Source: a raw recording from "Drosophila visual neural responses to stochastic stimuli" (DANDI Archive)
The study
The authors altered ion channel expression in single cell types of the fly's motion-detection circuit and asked how the timing of excitatory and inhibitory inputs relates to the speed tuning of motion detection. The direction-selective T4 (light edges) and T5 (dark edges) cells compare signals from neighbouring points in space; the amacrine cell CT1 is one of T4's inhibitory inputs.

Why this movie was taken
It is one of many recordings of CT1, from control flies and from flies with RNAi against the calcium channel cacophony in CT1. This is an RNAi fly (female). It is a living fly, optic lobe, two-photon imaging (930 nm), one panel. CT1 carries GCaMP6f, brighter when calcium rises. The session used visual stimuli, but what was shown during this clip, and when, is not stored. Stripes or uniform flicker are probably stray stimulus light. The clip is an excerpt (raw frames 7603-8382 of 11577), 4 frames averaged into one, so about 0.31 s per frame, 0 to 59.69 s at the stated 13 Hz (a series header says 3 Hz, taken as an error). Stored frames appear already motion-corrected, so black margins and jumps can occur. Contrast is fixed; bleaching is uncorrected; scale is not recorded; orientation may be rotated or mirrored. It was not chosen for its content and may be uneventful.

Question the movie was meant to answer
How does calcium in CT1 behave over time during a visual-stimulus session when cacophony is targeted by RNAi in this cell?

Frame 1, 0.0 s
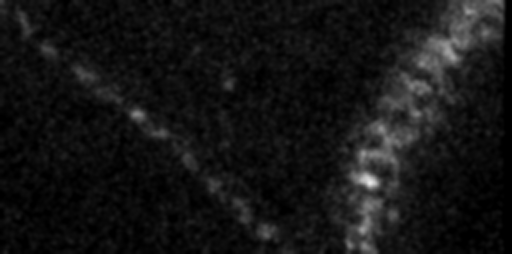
CT1 is a single, very large amacrine neuron in each optic lobe, and it places one terminal in nearly every visual column at two levels: layer 10 of the medulla, among T4 dendrites, and layer 1 of the lobula, among T5 dendrites. From other work, each terminal acts as a local unit, with responses to light increments in the medulla and to decrements in the lobula (PMC7069908). Medulla terminals are fed by Mi1 and Mi9, lobula terminals by Tm1 and Tm9 (PMC6338461). CT1 is GABAergic and is thought to inhibit both T4 and T5. Cacophony is the pore-forming subunit of the main presynaptic voltage-gated calcium channel, so knocking it down should reduce calcium entry. GCaMP6f reports the calcium itself, not voltage or release.

Here CT1 forms two strata: a broad band of lobed, partly ring-shaped profiles and a thin beaded band. CT1's lobula terminals are physically larger than its medulla ones (PMC6338461), so the broad band is probably lobula layer 1 and the thin one medulla layer 10. Without landmarks this stays uncertain, so I will call them the broad and thin strata. Most terminals are moderately or weakly fluorescent, while one in the broad stratum stands out. One frame cannot tell whether it holds more calcium, more indicator or more membrane in focus.

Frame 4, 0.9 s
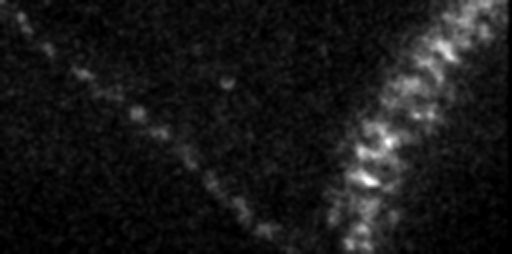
CT1's broad stratum gains fluorescence along its whole visible length, by about a third in 0.9 s, while the thin stratum hardly changes. Compact spots on ring-shaped profiles brighten most, but the fainter membrane around them brightens too. The spot that was already brightest gains least, partly because it is close to the top of the display range. The steady thin stratum argues against a general change in laser power or detection. The brain also starts to shift sideways during this second, so a small change of depth may contribute; a gain shared by nearly all of a lobed layer is harder to get from depth alone.

If the broad stratum is the lobula layer, a light decrement arriving through Tm1 and Tm9 could drive it; if it is the medulla layer, an increment through Mi1 could. The stimulus is unknown, and the fly's own movement could also raise activity. If the rise is calcium, the RNAi has not abolished calcium signalling here: residual cacophony, other calcium channels, calcium-permeable receptors or internal stores could supply it. Without control flies shown the same stimulus, this cannot be called smaller or slower than normal.

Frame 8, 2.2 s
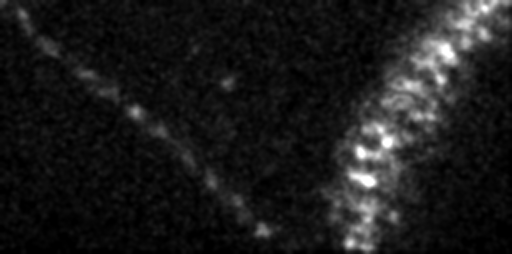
CT1's broad stratum keeps gaining fluorescence, about another third by 2.2 s, so this is a continuing rise rather than a plateau. Every part of the visible layer takes part, and the faint bars and arcs between the compact spots strengthen along with the spots. A depth shift would normally brighten some membrane and lose other membrane, so a shared gain like this is more consistent with calcium entering many terminals together. The brain is still displaced during these frames, and individual ring profiles blur and sharpen, so some of the change in shape is movement.

The climb lasts seconds, much longer than GCaMP6f needs to respond to a brief event, which suggests sustained drive or accumulating calcium. The thin stratum now starts to follow, about a seventh brighter over the interval. The two strata are therefore not independent here: they rise together, with the thin one smaller and later.

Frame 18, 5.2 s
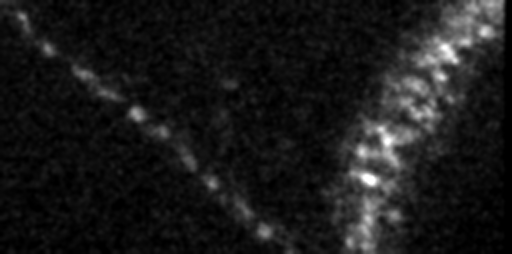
CT1's broad stratum peaks at about 3.1 s, nearly double its starting level, and then loses about a fifth of that by 5.2 s. The thin stratum has caught up: it jumps to its own peak at 3.1-4.0 s, roughly 60% above its start, and stays high afterwards. Both strata therefore took part in this first event, the thin one reaching half of its rise about a second later than the broad one. Different inputs, different calcium handling or the same change in brain state reaching them differently could explain the lag.

The brain shift that accompanied the rise ends near 2.8 s, yet both strata stay elevated. That persistence argues against the shift alone as the cause. A brief dip at 4.3-4.6 s appears in both strata and mostly recovers by 4.9 s, which fits a small movement better than two matching calcium dips. The slower fall of the broad stratum over seconds outlasts GCaMP6f's own decay, so drive is probably waning or calcium is being cleared gradually.

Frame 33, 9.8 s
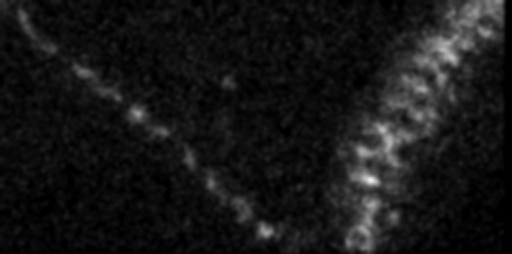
CT1's broad stratum declines slowly for four seconds and then drops more abruptly. From 5.2 to 9.2 s it loses about a seventh of its fluorescence, while the thin stratum stays nearly level. This fits a raised calcium level relaxing after the first event. Individual spots fluctuate without a shared rhythm on top of this trend.

From about 9.5 s the compact spots dim together: the two that flank a junction of ring profiles, the elongated spot below them and the bright upper ones. The bars and arcs between them hold more of their brightness, so a ring outline becomes easier to see as the spots fade. This could be calcium falling in particular terminals or parts of terminals, or a small change of depth that leaves thick membrane out of focus. The brain's sideways position changes little here, so a large movement is unlikely. The thin stratum dips by somewhat under a tenth at the same time. The hollow profiles are probably CT1 membrane wrapped around unlabelled neurites.

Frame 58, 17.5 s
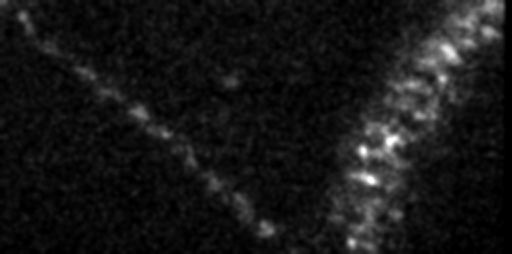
CT1's compact spots brighten together from about 14.8 s, after five seconds in a dim state. By 16-18 s the junction spot, its neighbour and the spot beneath the brightest upper terminal reach about 1.7-1.8 times their earlier level, and the elongated spot about 1.4 times. The bars and arcs around them stay within a few per cent. The broad stratum as a whole gains about a fifth to a quarter. A gain confined to particular sites, with neighbouring membrane unchanged, fits calcium rising in some terminals or parts of terminals, as separate compartments would allow. A small shift of depth onto thicker membrane would look similar and cannot be excluded, though it should usually dim something else.

The step takes one to two seconds and then holds, so the drive is sustained rather than a brief pulse. A visual stimulus is a reasonable guess, but its timing is not stored. The thin stratum does not follow. The recovery shows that the dimming near 9.8 s was not simply bleaching.

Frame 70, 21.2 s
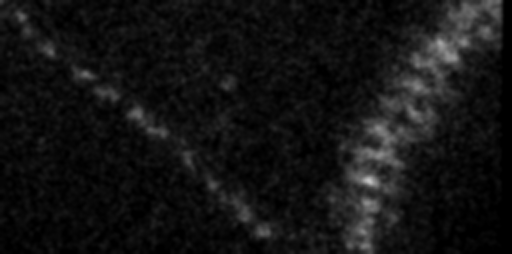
CT1's compact spots switch off together near 20 s, about five seconds after they came on. The junction spot, its neighbour and the spot beneath the brightest upper terminal fall to a little over half, while the bar joining the first two and the arc above them change by a tenth or less. The spots therefore seem to merge into a bar mainly because they fade and leave the bar exposed. The broad stratum loses about a quarter between 17.5 and 21.2 s and reaches its lowest level so far.

The same spots dimmed near 9.8 s, so ten seconds separate two similar falls. Such regular timing points to something imposed from outside, probably the visual stimulus, acting through calcium or, less likely, through a small stimulus-locked movement. The broad stratum's fall over one to two seconds is compatible with calcium entry stopping and GCaMP6f decaying. The thin stratum also loses about a tenth, beginning slightly earlier, near 19 s, so it is not wholly unaffected.

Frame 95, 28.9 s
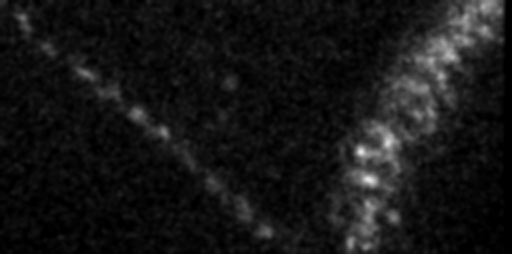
CT1's compact spots come on again near 25.2 s, five seconds after they went off, and stay on through 28.9 s. The junction spot, its neighbour and the spot beneath the brightest upper terminal reach about 1.5-1.9 times their dim level, whereas the bar between the first two and the arc above them stay within about 5%. The broad stratum as a whole gains roughly a quarter. The same sites respond as at 15 s, and their surroundings again stay constant, which strengthens the case for local calcium in those sites.

The alternation of about five seconds bright and five seconds dim fits a stimulus with two phases. In other work the two CT1 strata prefer opposite light changes, decrements in the lobula and increments in the medulla (PMC7069908), so such a preference could produce this, but nothing here reports the light. Weak changes in the ring outlines between 22 and 25 s show that a small depth contribution remains. The thin stratum shows no matching step.

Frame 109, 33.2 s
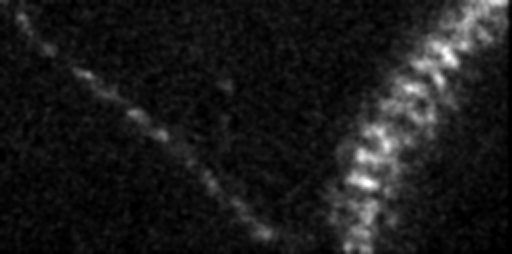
CT1's broad stratum first loses its bright spots and then enters a second large shared rise. The spots fall to about half near 29.8 s, again ten seconds after their previous fall, while the bar and arc beside them do not dim. From about 32.0 s everything in the layer brightens: by 33.2 s the stratum as a whole is some 60% above its 30.5-31.5 s level, with the bars and arcs taking part as well as the spots. This differs from the steps at 15 and 25 s, which spared those bars and arcs, and resembles the rise at the start of the clip.

As in that first event, the brain shifts sideways at the same time, beginning about 32.5 s. The fly was probably moving, and walking or struggling could raise visual activity, change what the eye sees or alter depth slightly. A gain shared by the whole layer fits calcium entering many terminals together, with movement probably adding to it. The thin stratum has not yet risen; it dips briefly at 32.9 s.

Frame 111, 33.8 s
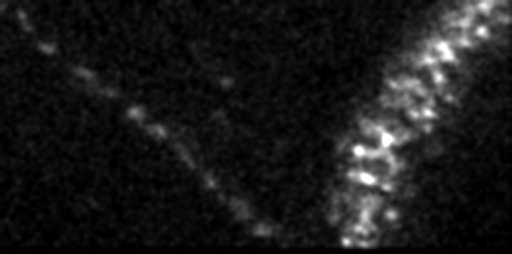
CT1's broad stratum continues its second shared rise, gaining about another tenth in 0.6 s while the brain is still displaced. The junction spot, its neighbour and the elongated spot below now reach the top of the display range, so their true gain is underestimated. The membrane pattern around them sharpens and shifts at the same time: a thin bridge joins the two spots, a hollow profile opens below, and the ring higher up breaks into lobes. Reshaping within 0.3 s is movement, not calcium.

Movement and calcium are therefore mixed here, but the overall level is hard to attribute to a new slice alone. At 16-18 and 26-29 s the same spots stood out in a similar arrangement, yet the layer as a whole was only about 70% as bright as it is now. The thin stratum flickers upward at 33.5 s and falls back by 33.8 s, too briefly to call a response.

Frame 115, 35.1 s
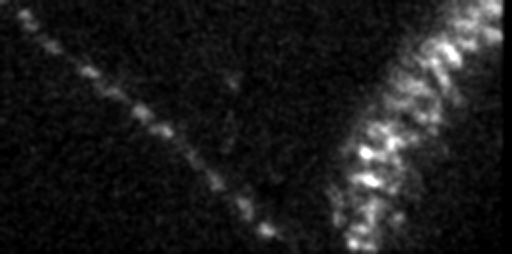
CT1's broad stratum has reached a plateau, about 75-80% above its level at 31 s, and holds it while the brain rocks. In the upper part of the layer, a compact spot beneath the brightest terminal becomes a slender, oblique process by 34.2 s, is a spot again at 34.8 s and a process once more at 35.1 s; the ring beside it breaks up and re-forms on the same schedule. Neurites do not regrow and retract this fast, so nearby slices are alternating; muscle contraction or another body movement is a likely cause. The layer's overall fluorescence changes by only a few per cent through these alternations, which shows how little such rocking need alter the total and supports a calcium contribution to the rise.

The brightest upper terminal stays bright in both slices. The thin stratum is now rising too: it flickers, but by 34.5-35.1 s it stands about 40% above its level at 31-33 s, again later than the broad one. Both strata sharing an elevated state during a movement bout suggests a change that reaches the whole cell or its inputs.

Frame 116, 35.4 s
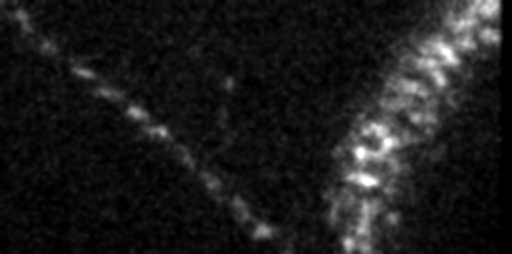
CT1's overall fluorescence does not change here: both strata stay within about 1% over 0.3 s, so the raised level reached by 35.1 s simply continues. A slightly different slice of the broad stratum has come into focus. The junction spot, its neighbour and a lobed arc above them join into a nearly complete ring around a dark core, with a thin bridge as its lower edge, and the oblique process higher up shortens to an elongated bead. This is a useful separation of effects: shape changes clearly while the total does not.

The ring suggests that the two spots may be thick parts of one column's terminal, wrapped around unlabelled neurites, though they could equally belong to neighbours that touch. Differences between their brightness would then be weak evidence for separate calcium signals.

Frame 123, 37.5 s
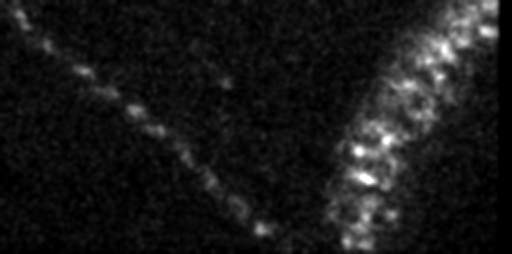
CT1's broad stratum begins to fall, losing about an eighth over these two seconds after its plateau. Most of the layer takes part, while the compact spots remain its most prominent sites, so the second shared event is subsiding gradually, as the first one did. The displacement of the brain that accompanied the rise ended by 35.1 s, so a high level that relaxes slowly after the movement is over is better explained by calcium than by the movement. The decline is slower than GCaMP6f's own decay, which points to waning drive or gradual clearance.

Higher in the layer, a patchy cluster blurs at 36.0 s, opens around a dark core by 36.3 s, blurs again at 37.2 s and is a clearer ring at 37.5 s, so small focus changes continue on top. The persistence of the spots fits sustained local calcium, more indicator or thicker membrane; nothing here separates these. The thin stratum flickers but stays well above its level before the event.

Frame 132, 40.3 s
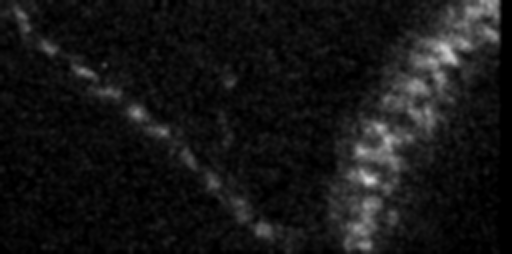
CT1's compact spots switch off together near 40 s, the fourth such fall in the clip and again ten seconds after the previous one. Until 39.4 s the broad stratum declines only slowly; then it loses about a sixth in under a second. The junction spot, its neighbour and the spot beneath the brightest upper terminal drop steeply, while the bar between the first two and the arc above them keep most of their brightness. The mid-layer ring also loses its clear outline, so a small depth change may contribute.

Falls near 9.8, 20.0, 29.8 and 40 s make chance unlikely and point to a repeating external cause, probably the visual stimulus. The brain movements seen near 1-3 and 32-35 s follow no such rhythm. A fall completed in about a second is compatible with GCaMP6f's decay once calcium entry stops. The thin stratum also dips by roughly a tenth, so lower laser power is not excluded by that stratum, but the unchanged bar and arc beside the fading spots exclude it.

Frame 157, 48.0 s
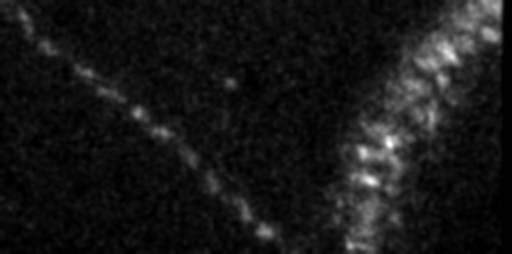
CT1's compact spots stay in their dim state for several seconds and then come back on, partly at 43.4 s and fully from about 45 s. The junction spot, its neighbour and the spot beneath the brightest upper terminal gain about 40-50%; the bar beside them gains about a tenth and the arc above loses about a tenth. The broad stratum as a whole gains about a fifth by 47 s. The same sites did this near 15 and 25 s, so this is the third such local step, and its main phase again begins about five seconds after a fall. A repeating stimulus acting on calcium in these sites remains the best explanation.

The arc's slight loss means that some change of depth is mixed in here, and the mid-layer ring certainly changes slice, ending as a slender upright process. No large brain movement accompanies the step. The thin stratum gains only a few per cent. Recovery argues against bleaching as the cause of the earlier dimming.

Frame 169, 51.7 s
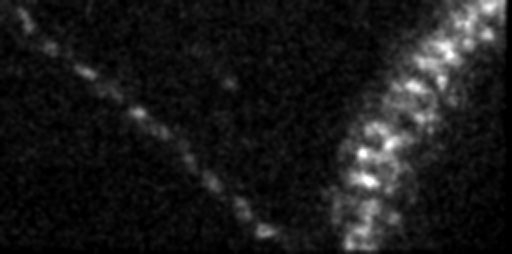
CT1's two strata briefly move in opposite directions, the clearest sign in this clip that they can be driven separately. Near 50 s the broad stratum's spots fade, ten seconds after the fall at 40 s, and the thin stratum begins to dim along its whole length, to about half by 50.8 s. While the thin stratum is still at its lowest, the broad one rises steeply, by 64% between 50.5 and 51.7 s, with bars and arcs brightening as well as spots. One detector or laser change cannot lower one stratum and raise the other.

In other work CT1 responds to light increments in the medulla and to decrements in the lobula (PMC7069908), so one light decrement could lower a thin medulla stratum and raise a broad lobula one; the reverse assignment would need an increment. The stimulus is not recorded, so this is a guess. The thin beads keep their arrangement as they fade, which favours calcium over loss of focus, but a bout of brain movement begins near 51 s and may contribute. By 51.7 s the thin stratum has largely recovered.

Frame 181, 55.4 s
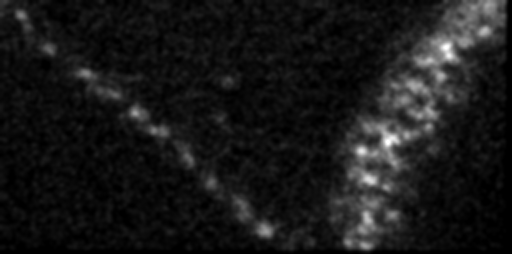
CT1's broad stratum climbs to a third shared peak at 52.9-53.2 s and then loses a quarter by 55.4 s, while the thin stratum does the opposite. The thin stratum rises about 25% above its 51.7 s level by 53.8 s and stays high as the broad one falls. As in the first event, it peaks later than the broad stratum. Opposing changes at the same moment rule out laser power or bleaching as the main cause.

The brain is displaced through much of this interval, so part of the frame-to-frame unevenness, such as the blurring at 54.8 s, is movement. All three large shared rises in the clip, at 0-3, 32-34 and 51-53 s, came with such movement. The fly's activity may therefore be raising CT1 calcium, either through what it sees when it moves or through its internal state, though a depth change cannot be wholly excluded. The broad stratum's fall between 53.2 and 55 s is faster than after the first two peaks but still longer than GCaMP6f's decay.

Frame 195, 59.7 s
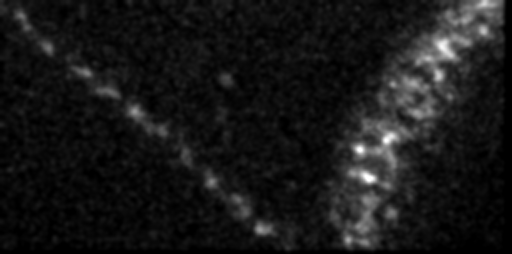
CT1 shows no further large event. The broad stratum drifts down by about 4% over these four seconds, with its compact spots still on, and the thin stratum stays near its raised level. The third event has therefore largely relaxed in the broad stratum but not in the thin one. The mid-layer ring opens around its dark core at 56.9, 58.2 and 59.7 s and breaks into lobes in between, and the spot beneath the brightest upper terminal becomes a slender process at 58.2 s and a spot again by 59.7 s, so small focus changes continue while the total barely moves.

The junction spot and its neighbour also border a second dark core below, closed by the elongated spot and a side arc. They may therefore lie where neighbouring columns meet rather than in one column.

Across this minute, slow shared rises with brain movement and steps on a roughly ten-second cadence are both present in this RNAi fly. Without matched controls or stimulus timing, neither can be attributed to cacophony knockdown.

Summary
CT1 is one amacrine neuron with a terminal in nearly every visual column of medulla layer 10 and lobula layer 1. Its terminals act as local units, responding to light increments in the medulla and decrements in the lobula (PMC7069908). Its lobula terminals are the larger ones (PMC6338461), so the broad lobed stratum here is probably lobula and the thin beaded one medulla, though this is not certain.

The broad stratum showed two kinds of change. Three large rises involved the whole visible layer: it nearly doubled by 3.1 s, and rose about 75-80% at 32-34.5 s and 75% at 50.5-53 s. The first two subsided over five to seven seconds; the third lost a quarter within about two. The thin stratum rose too, by about 40-60% in the first two events, and usually later. Each rise came with a shift of the brain, so the fly was probably moving. Between these, compact spots switched off near 9.8, 20, 29.8, 40 and 50 s and on near 15, 25 and 45 s, by about 1.4-1.9 times, while bars and arcs beside them changed little.

Near 50.8 s the thin stratum had fallen to about half while the broad one was rising. Fluorescence was not lost progressively, so strong bleaching is unlikely.

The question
The movie answers this partly. In this RNAi fly CT1 fluorescence is not static: it makes large shared rises over one to three seconds with slow decay, and local steps with a cadence of about ten seconds that suggests a repeating stimulus. Calcium signalling therefore probably persists, but knockdown strength is unknown. Small depth changes contribute: when dim and bright frames with similar membrane patterns are compared, the three peaks are still about 1.4-1.5 times brighter.

Three control recordings and two other RNAi recordings also fluctuate, including a rise of about 40% in one control and brief shared dips in one RNAi fly. Stimuli, zoom and movement differ between them, so neither response size nor speed can be attributed to cacophony RNAi, and release was not measured.

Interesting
1. Large rises coincide with brain movement and outlast it in the first two events. Self-generated visual input or an active-state signal could raise CT1 calcium; depth change is the rival. The coincidence is three out of three, its cause is uncertain. Recording leg movement with a calcium-insensitive red marker in CT1 would test it.

2. The ten-second cadence of the spots probably reflects the stimulus. Confidence is moderate, because a small stimulus-locked depth change could imitate it. Aligning the trace to the stored stimulus, or repeating it in darkness, would decide.

3. Opposite changes of the two strata near 50.8 s fit one light change acting on compartments with opposite preferences. Confidence is moderate to low, since it happened once and close to a movement bout. Full-field light and dark steps, with the layers identified by a neuropil marker, would test both the idea and the naming of the strata.

